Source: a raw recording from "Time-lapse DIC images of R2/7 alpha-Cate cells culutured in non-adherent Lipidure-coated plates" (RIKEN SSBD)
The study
The authors compare how three epithelial cell lines (human R2/7 alpha-Cate, dog MDCK II, mouse EpH4) behave, and whether and how they aggregate, when dissociated and kept in suspension in wells that do not allow attachment.

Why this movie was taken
It is the MDCK II (dog kidney) recording in that comparison; a companion movie shows EpH4, a different line and not a replicate. Cells are in one Lipidure-coated U-bottom well of a 96-well plate, in DMEM with 10% serum, with no recorded drug, matrix or stimulus. Grey is transmitted light (recorded as DIC), 10x, one focal plane, no fluorescence. Left: whole field, 1.30 µm per pixel (the archive lists 1.19). Right: a region of the same frame enlarged 2x, 332 µm wide. There are 49 frames, one every 30 min, 0 to 24 h; imaging began after 1-2 h of settling, so earlier events are missing. The number seeded is unknown. The curved bottom lets gravity draw cells toward its lowest point. Uneven shading and stationary blurred rings probably come from the optics or plate. Contrast is fixed; there is no registration or background correction.

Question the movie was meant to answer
How do the positions, contacts, shapes and grouping of suspended MDCK II cells change, if at all, over 24 h without attachment?

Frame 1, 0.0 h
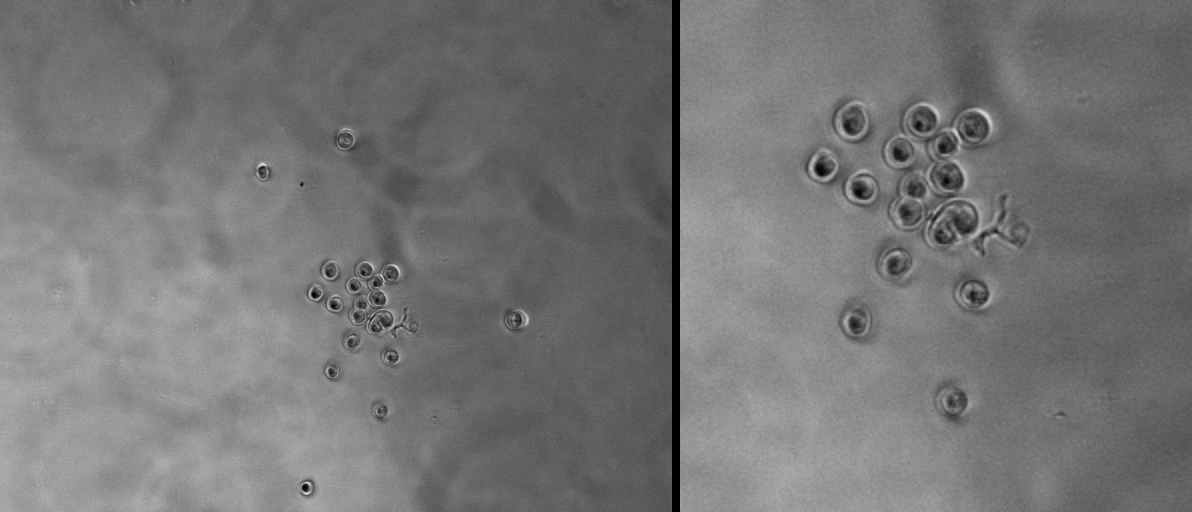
MDCK II cells come from dog kidney tubule and normally form a polarized sheet. Integrins anchor the sheet to matrix, while E-cadherin, linked to actin through β- and α-catenin, joins neighbours at adherens junctions that tight junctions then seal. Here the cells have been dissociated, and the Lipidure coating denies them a surface to grip, so the recording asks what cell-cell adhesion and the cortex can do alone. In other epithelia, chance contacts between suspended cells recruit cadherin, spread and compact into a smooth aggregate. Anchorage loss can also trigger anoikis, so survival is a second open question.

At this point the population is gathered but mostly not joined. About 16 cells lie in a loose group, probably brought together by gravity, with about four outliers. Nearly all are round, as expected when cortical tension acts without adhesion. Several pairs touch, but they keep their curved outlines, so contacts have barely expanded. The exception is a doublet in which one cell curves around its neighbour within a nearly continuous outline. It could be an incompletely dissociated pair, recent daughters, an early strong junction or even one cell enclosing another; a single frame cannot decide. The branched object beside it looks like debris or a fibre, and could offer a foothold.

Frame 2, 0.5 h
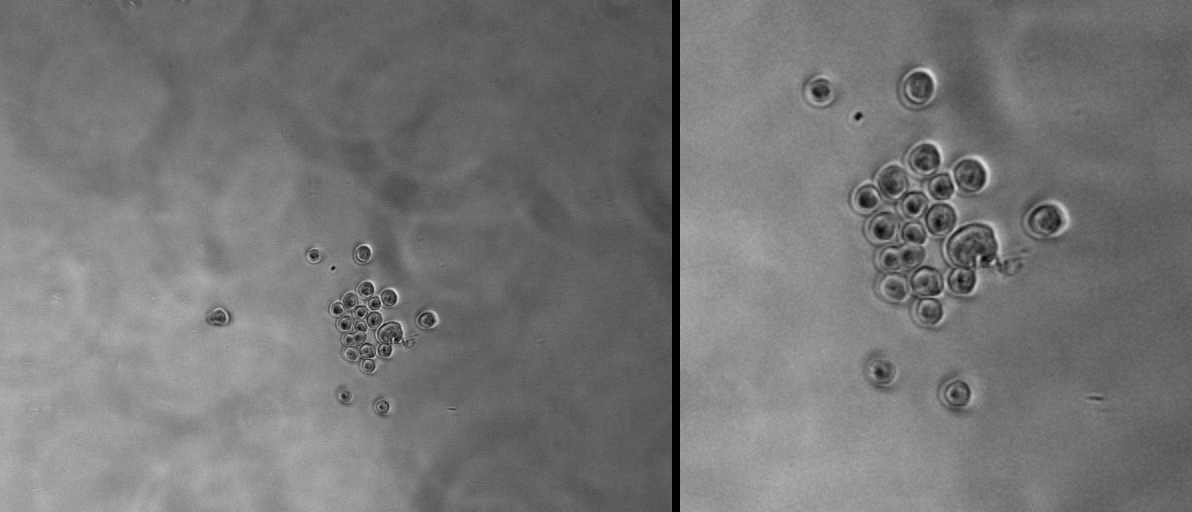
The MDCK II cells are mainly being gathered by gravity, before adhesion has done much. Outliers on several sides have moved inward by roughly 100 µm or more in 30 min, and a small inert particle above the group travelled a similar distance in a similar direction. That favours sliding down the curved well, perhaps with fluid flow, over crawling or chemotaxis. Another cell has appeared to the left, probably still on its way in.

This crowding gives E-cadherin more chances to engage. The group is tighter, and one pair now shares a flattened border, which may be early contact expansion, though overlap could look similar. Most neighbours stay rounded with open gaps, so cortical tension still seems to outweigh adhesion.

The large doublet now has a broader, smoother outline with a notch, and the branched object lies against it, shorter or folded. The cells may be compacting or handling the fibre, but simple rotation could explain both changes.

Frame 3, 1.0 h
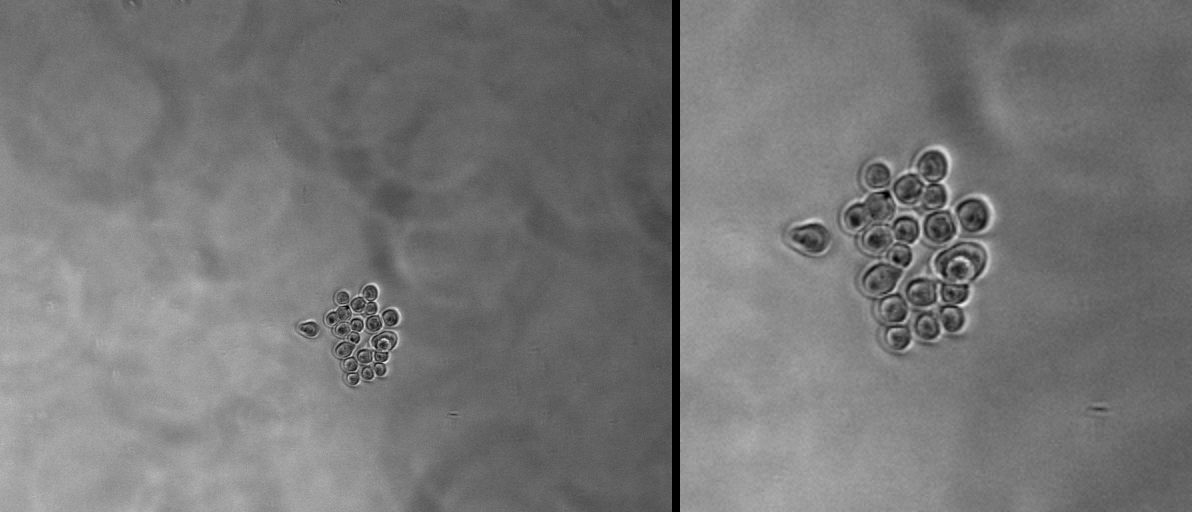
The MDCK II cells have nearly finished gathering, and their own adhesion and cortex are beginning to shape the group. The outliers above, below and to the right have joined, while the left-hand cell has come about 100 µm closer. Inward movement from opposite sides fits settling toward the well's low point. The dark speck now on an upper-left cell is probably the inert particle, carried in too.

Several neighbours now meet along flatter borders with angular corners, especially in the lower right, suggesting E-cadherin contacts are spreading locally. Open gaps and a scalloped edge show that the group has not compacted. The incoming cell is teardrop-shaped and another has a pointed end, so some cortices are asymmetric without a matrix, perhaps through protrusion, although overlap could explain the second.

In the large doublet, a round, bright-rimmed body now sits against a crescent-shaped partner. Rather than smooth compaction, this suggests one cell lying over or partly enclosed by another; a vacuole remains possible. The branched object is no longer visible beside it.

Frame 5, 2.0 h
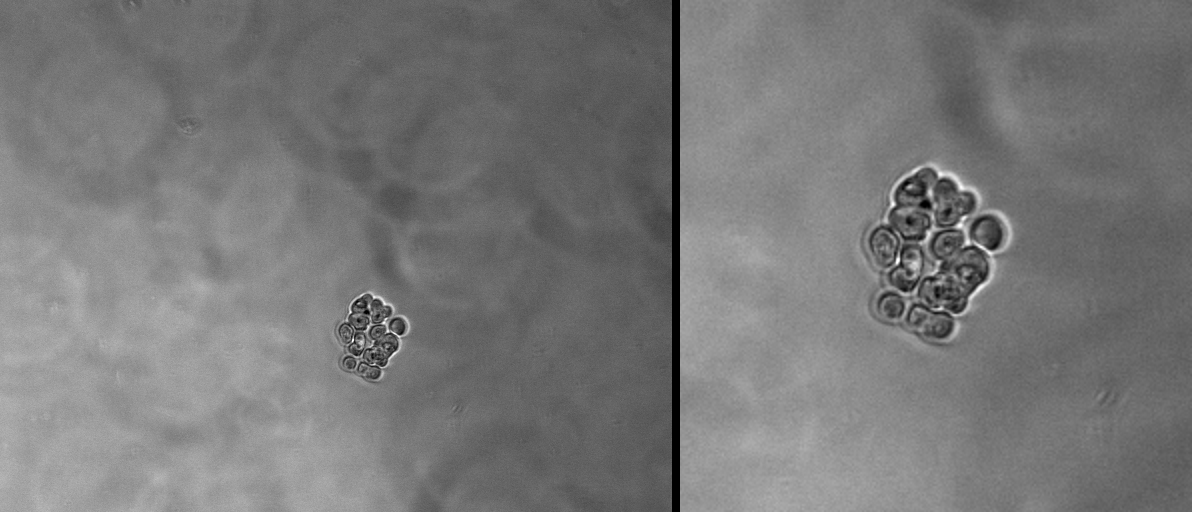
The MDCK II cells are shifting from a settled pile to several small adherent clumps. By 2.0 h, pairs and triplets share continuous outlines with little visible boundary between them, notably at the top and bottom edges. This is what E-cadherin contacts would produce as they expand and the cortex relaxes along them. Gaps persist between clumps, so adhesion seems to be strengthening locally, before the whole group compacts.

At 1.5 h, cells in the upper part already overlapped, and one lower cell stood apart from neighbours that had drawn in faster. Neighbours were therefore still rearranging, and the contacts were probably not yet locked. Some cells now lie over others, so fewer countable outlines need not mean cell loss, and overlap could exaggerate the apparent fusion.

The left-hand cell joined by 1.5 h and its point is gone, through retraction or rotation. Two edge cells, at the right and lower left, remain round, suggesting weaker engagement. The doublet now merges with its neighbours, so the enclosure question stays open.

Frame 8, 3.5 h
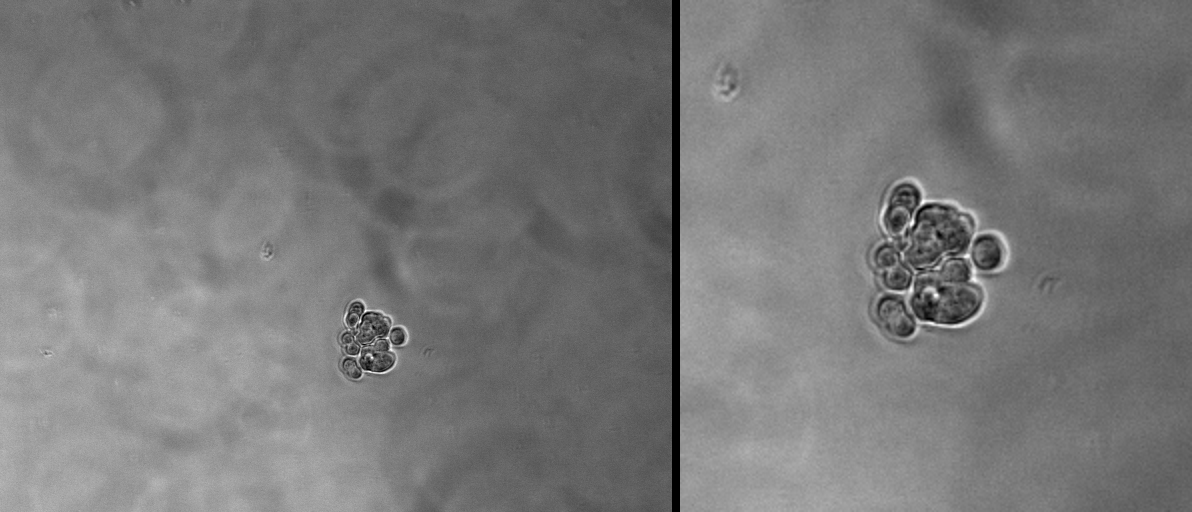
The MDCK II cells are compacting clump by clump, so the group is resolving into two main adherent masses with small satellites. In the lower mass, scalloped borders give way to a smooth kidney-shaped outline by 3.0 h; the upper mass follows by 3.5 h. Expanding E-cadherin contacts, with actomyosin tension along the free surface, would produce this smoothing, although overlap may also hide internal borders.

A distinct boundary still separates the masses, so compaction within clumps is outpacing fusion between them. Along the left, cells regroup into pairs, showing that weaker contacts still permit rearrangement. One cell or pair there looks rod-like at 2.5 h, but not afterward, perhaps through brief stretching or tilting.

The right-hand cell stays round despite lying beside the group throughout, so proximity alone is not enough; it may lack functional cadherin, be unhealthy or be preparing to divide. The bright spot in the lower mass could be a gap or vacuole, and does not establish a lumen.

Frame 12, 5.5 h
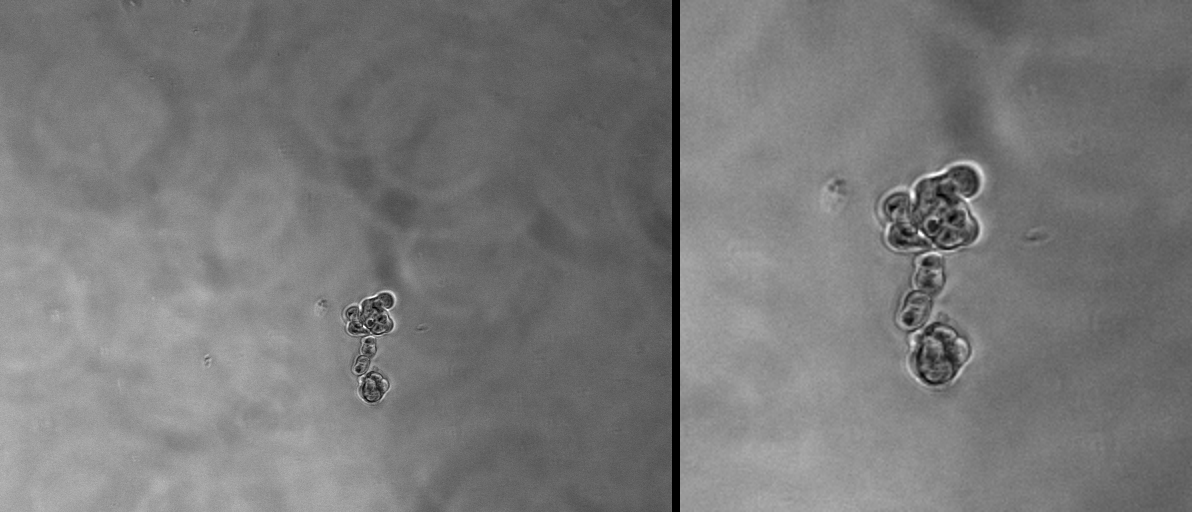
The MDCK II clumps are separating from one another while their own cells stay together, so the boundary between the two main masses was a weak contact. It opens from one side at 4.0 h, narrows to a point by 4.5 h and is gone by 5.0 h, when the left-hand cells form the only bridge. By 5.5 h that bridge has swung into a chain and the mass centres are roughly twice as far apart, about 90 µm. One free particle is still drifting inward and another, close by, hardly moves, so a strong outward flow is an unlikely cause. Probably each mass rounds under its own cortical tension and shape changes lever the clumps apart, with bridging cells pivoting on small junctions. The chain may be adherent, though bright seams leave its links uncertain.

The upper mass appears to turn with its satellites, suggesting mechanical coupling. The right-hand cell now shares a broader border with it, so it was slow to engage rather than unable to adhere. The lower mass becomes lobed, then rounder, still remodelling.

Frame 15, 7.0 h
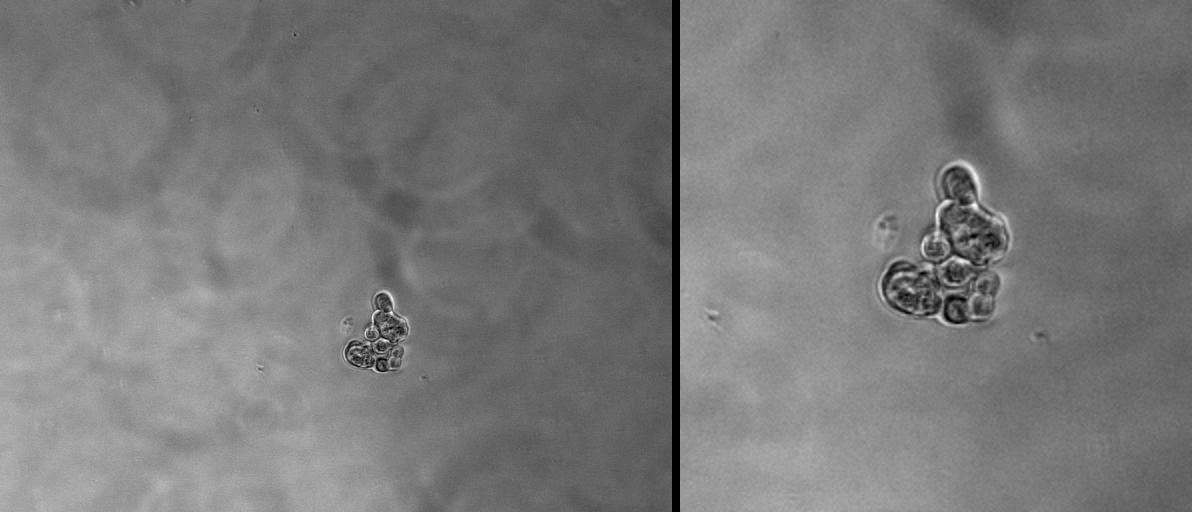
The MDCK II clumps come back together as the chain of cells folds, so the separation was reversible and the chain behaved like a string of adherent cells on flexible hinges. The chain kinks by 6.0 h, but the masses close most of their gap only between 6.5 and 7.0 h, their centres going from about 85 to 50 µm apart as the linking cells collapse into a cluster between and beside them. Small E-cadherin junctions would permit this pivoting, while gravity in the curved well probably favours folding. Active contraction remains possible. A narrow gap between chain and lower mass at 6.0 h leaves that link uncertain.

Within the upper mass, cells merge into a smoother outline, consistent with continued compaction. The lower mass shows rounded cells along one side at 6.0 h, then looks compact again, through remodelling or turning. Open gaps remain in the new cluster, so re-contact is not yet fusion.

The cell I described as gaining a broader border rounds up on a narrower neck at 6.0-6.5 h, then by 7.0 h lengthens and meets the mass along most of its own width. Its engagement is reversible within an hour.

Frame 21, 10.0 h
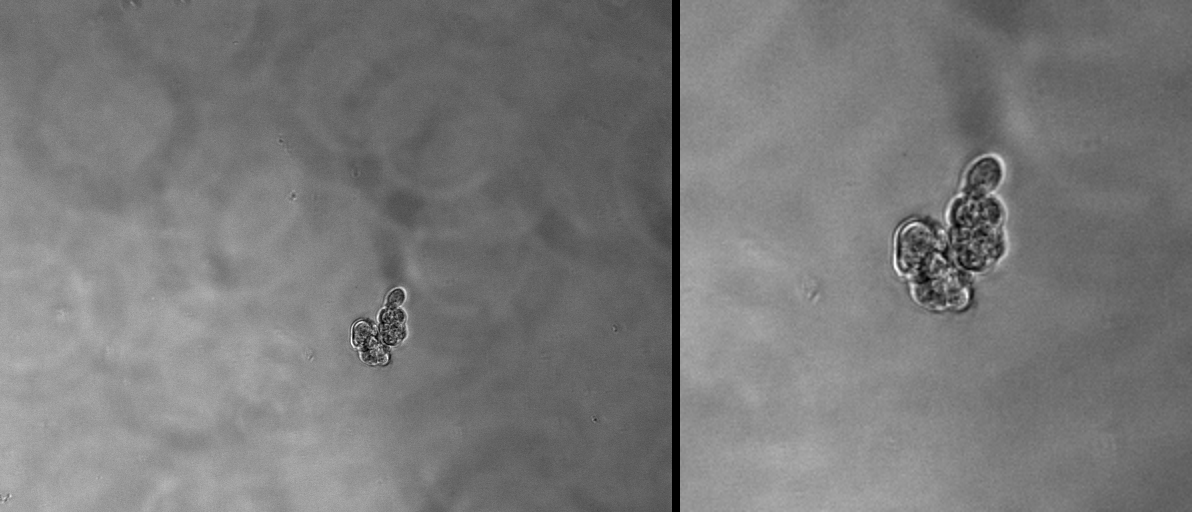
The MDCK II cells that linked the masses are now joining the lower mass, so the chain is becoming tissue rather than just folding. They still ring an open gap at 7.5 h, stack closely by 8.0-8.5 h, and by 10.0 h form a nearly continuous mass with the lower clump. Expanding E-cadherin contacts would close such gaps, although overlap may hide some borders. The last step is quick: between 9.5 and 10.0 h the lower clump swings up beside the upper mass, suggesting its junctions still act as a hinge. A cleft remains between them, so side-by-side contact has not produced fusion.

The upper mass lengthens into a smooth column by 8.5-9.5 h, then shows a waist at 10.0 h. It has not rounded up, perhaps because its junctions resist cell rearrangement; turning could also alter its profile. Its end cell is now an elongated capsule joined along most of its own width, about 17-18 µm, at 8.0-9.5 h; a neck of roughly 14 µm returns by 10.0 h. It is therefore well engaged for hours without being drawn in. Transient bands across it do not establish a division.

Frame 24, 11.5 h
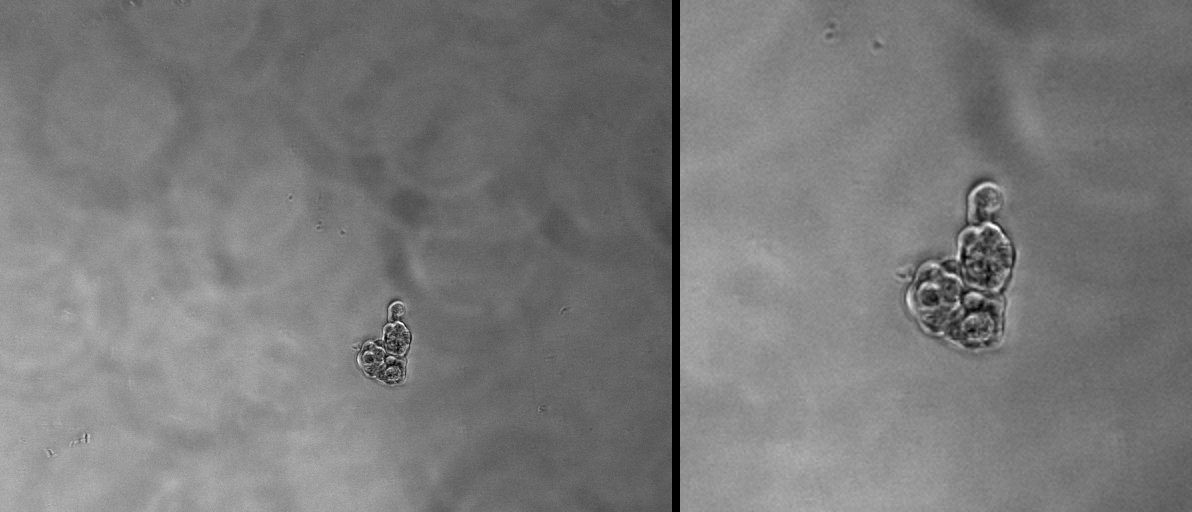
The MDCK II masses are widening their contacts with one another, so the group now behaves as three adherent lobes packed around a common junction. The lower clump opens back into two lobes by 10.5 h, so the nearly continuous mass I described at 10.0 h was partly overlap, or its junction was still weak. The upper mass then sits over the right-hand lobe, and the small gap where the three meet is much less distinct by 11.5 h. E-cadherin contacts spreading inward from the touching edges would draw such a gap shut. However, the bright rim round the whole group fades and turns dark over the same interval, so the lobes now lie at another focal level, which could also hide the gap. Clear borders remain, so fusion is incomplete.

The upper mass loses its waist and becomes a smooth oval between 11.0 and 11.5 h, suggesting that its cells can still rearrange under cortical tension, unless it has turned. Its end cell instead becomes rounder and paler on a distinct stalk. It stays tethered without being drawn in; because it pales as the group's rim reverses, focus is the likelier reason, and nothing here shows declining health.

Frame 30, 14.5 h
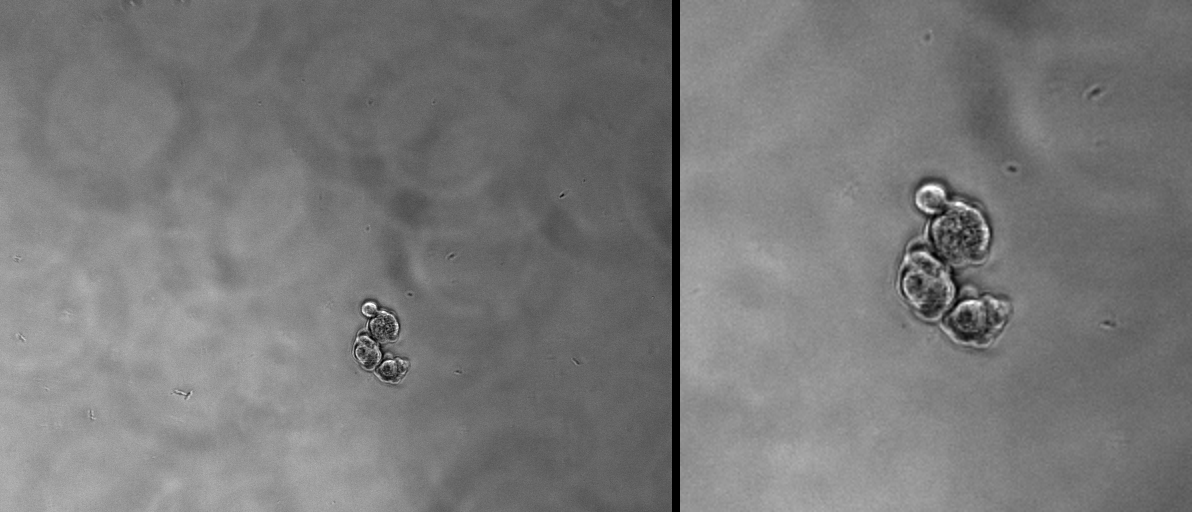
The three MDCK II lobes open from a packed triangle into a C-shaped chain, so stable adhesion within lobes still isn't matched by adhesion between all of them. A narrow dark cleft is visible where they meet from 12.0 h. They stay packed to 13.5 h, then the upper mass and lower lobe part, with a wide gap by 14.5 h. The left lobe keeps contact with both and acts as the hinge. The contact I described as widening at 11.5 h was therefore weak, or partly overlap. Probably few E-cadherin junctions had matured there, and rounding under cortical tension levered it open; passive tipping or flow could contribute.

The upper mass changes from oval to nearly round with less distinct internal borders, consistent with further compaction, though turning could contribute. The lower lobe instead becomes more irregular on its free side, suggesting loosened cells or blebs. A ring-like body inside it could be a cell, vacuole or small cavity, not a proven lumen.

The end cell elongates, looks pinched at 13.0 h, then becomes round and bright by 14.0 h, still attached by a small contact. It stays pale throughout, as expected if it sits off the focal plane, while its changing shape suggests an active cortex; division remains unproven.

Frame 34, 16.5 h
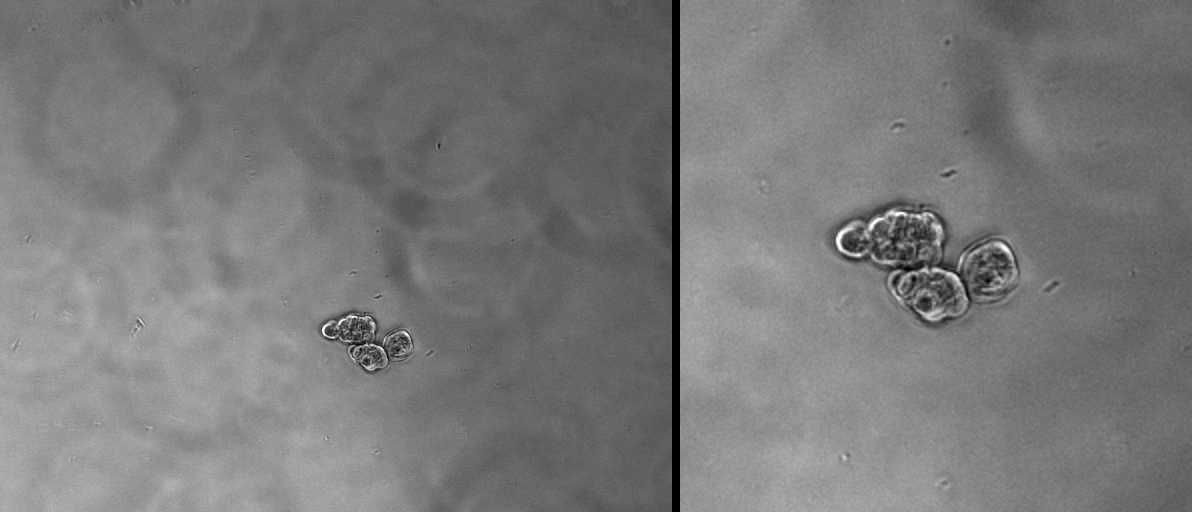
The MDCK II lobes are still loosening and re-compacting, so their smooth shape looks like a changing balance between E-cadherin adhesion and cortical tension, not a finished state. The upper mass breaks into rounded bulges at 15.0 h, is smooth again by 15.5 h and is scalloped by 16.5 h. The compaction I inferred at 14.5 h was therefore not stable. Individual cells probably round up as contacts shrink, then are drawn back; blebbing or a different side turning into view could look similar. The lower lobe goes the other way, from ragged to a smooth, rounded outline, so its irregular edge did not signal irreversible breakup.

The chain also turns largely together, mostly by 15.5 h, so even its narrow junctions transmit force, although flow may drive the turn. The middle lobe remains the hinge, but its contact with the right-hand lobe is small at 16.5 h. The end cell's contact narrows at 15.5 h, then broadens by 16.5 h, suggesting renewed engagement unless overlap exaggerates it.

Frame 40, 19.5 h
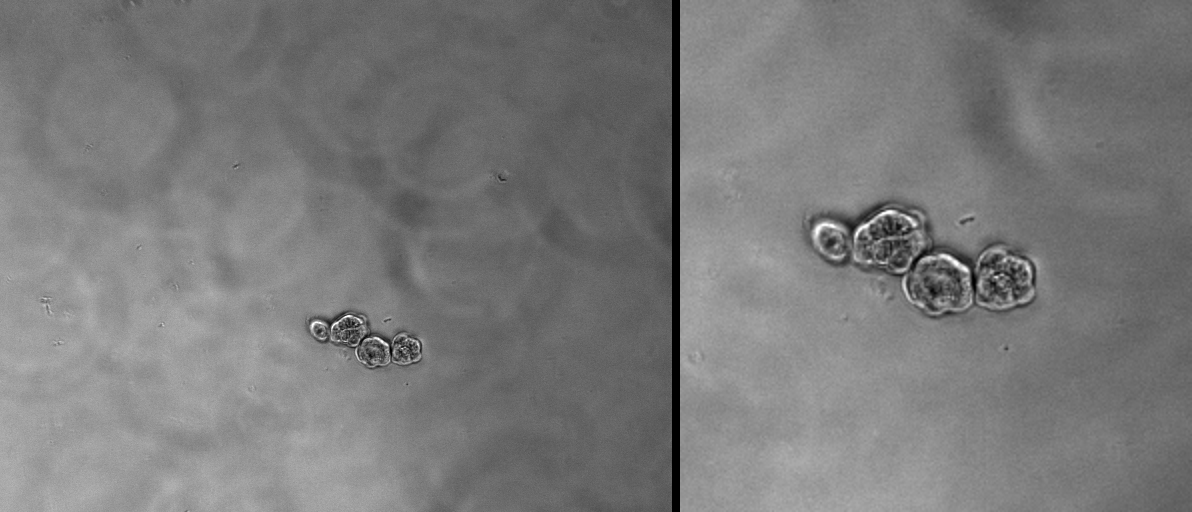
The MDCK II lobes unfold from a C into a wide, shallow bend, so 19 h of contact has still not pulled them into one spheroid. The unfolding is spread over the interval rather than a single swing: the angle at the middle lobe widens from about 95° at 16.5 h to about 110° at 17.5 h and 140° at 19.5 h, with the largest step at 18.0-18.5 h. Such slow opening suggests junctions that yield gradually, or gentle tipping. The two junctions behave differently. The right-hand lobe's small contact broadens from 17.5 h into a flat border by 18.5-19.5 h, as expected if E-cadherin adhesion is spreading there, while the upper mass's contact narrows. Tension within lobes probably still outweighs adhesion between them.

The upper mass smooths and rounds by 18.5-19.0 h, then looks broader at 19.5 h, with seams dividing it into several cells. Turning or focus may have exposed those borders; a line across it could be a cell interface or early cleft, not a proven lumen. The right-hand lobe goes from smooth to scalloped, another sign that compaction is unstable. The end cell elongates and rounds again, and its contact is now slight, so the renewed engagement at 16.5 h did not last.

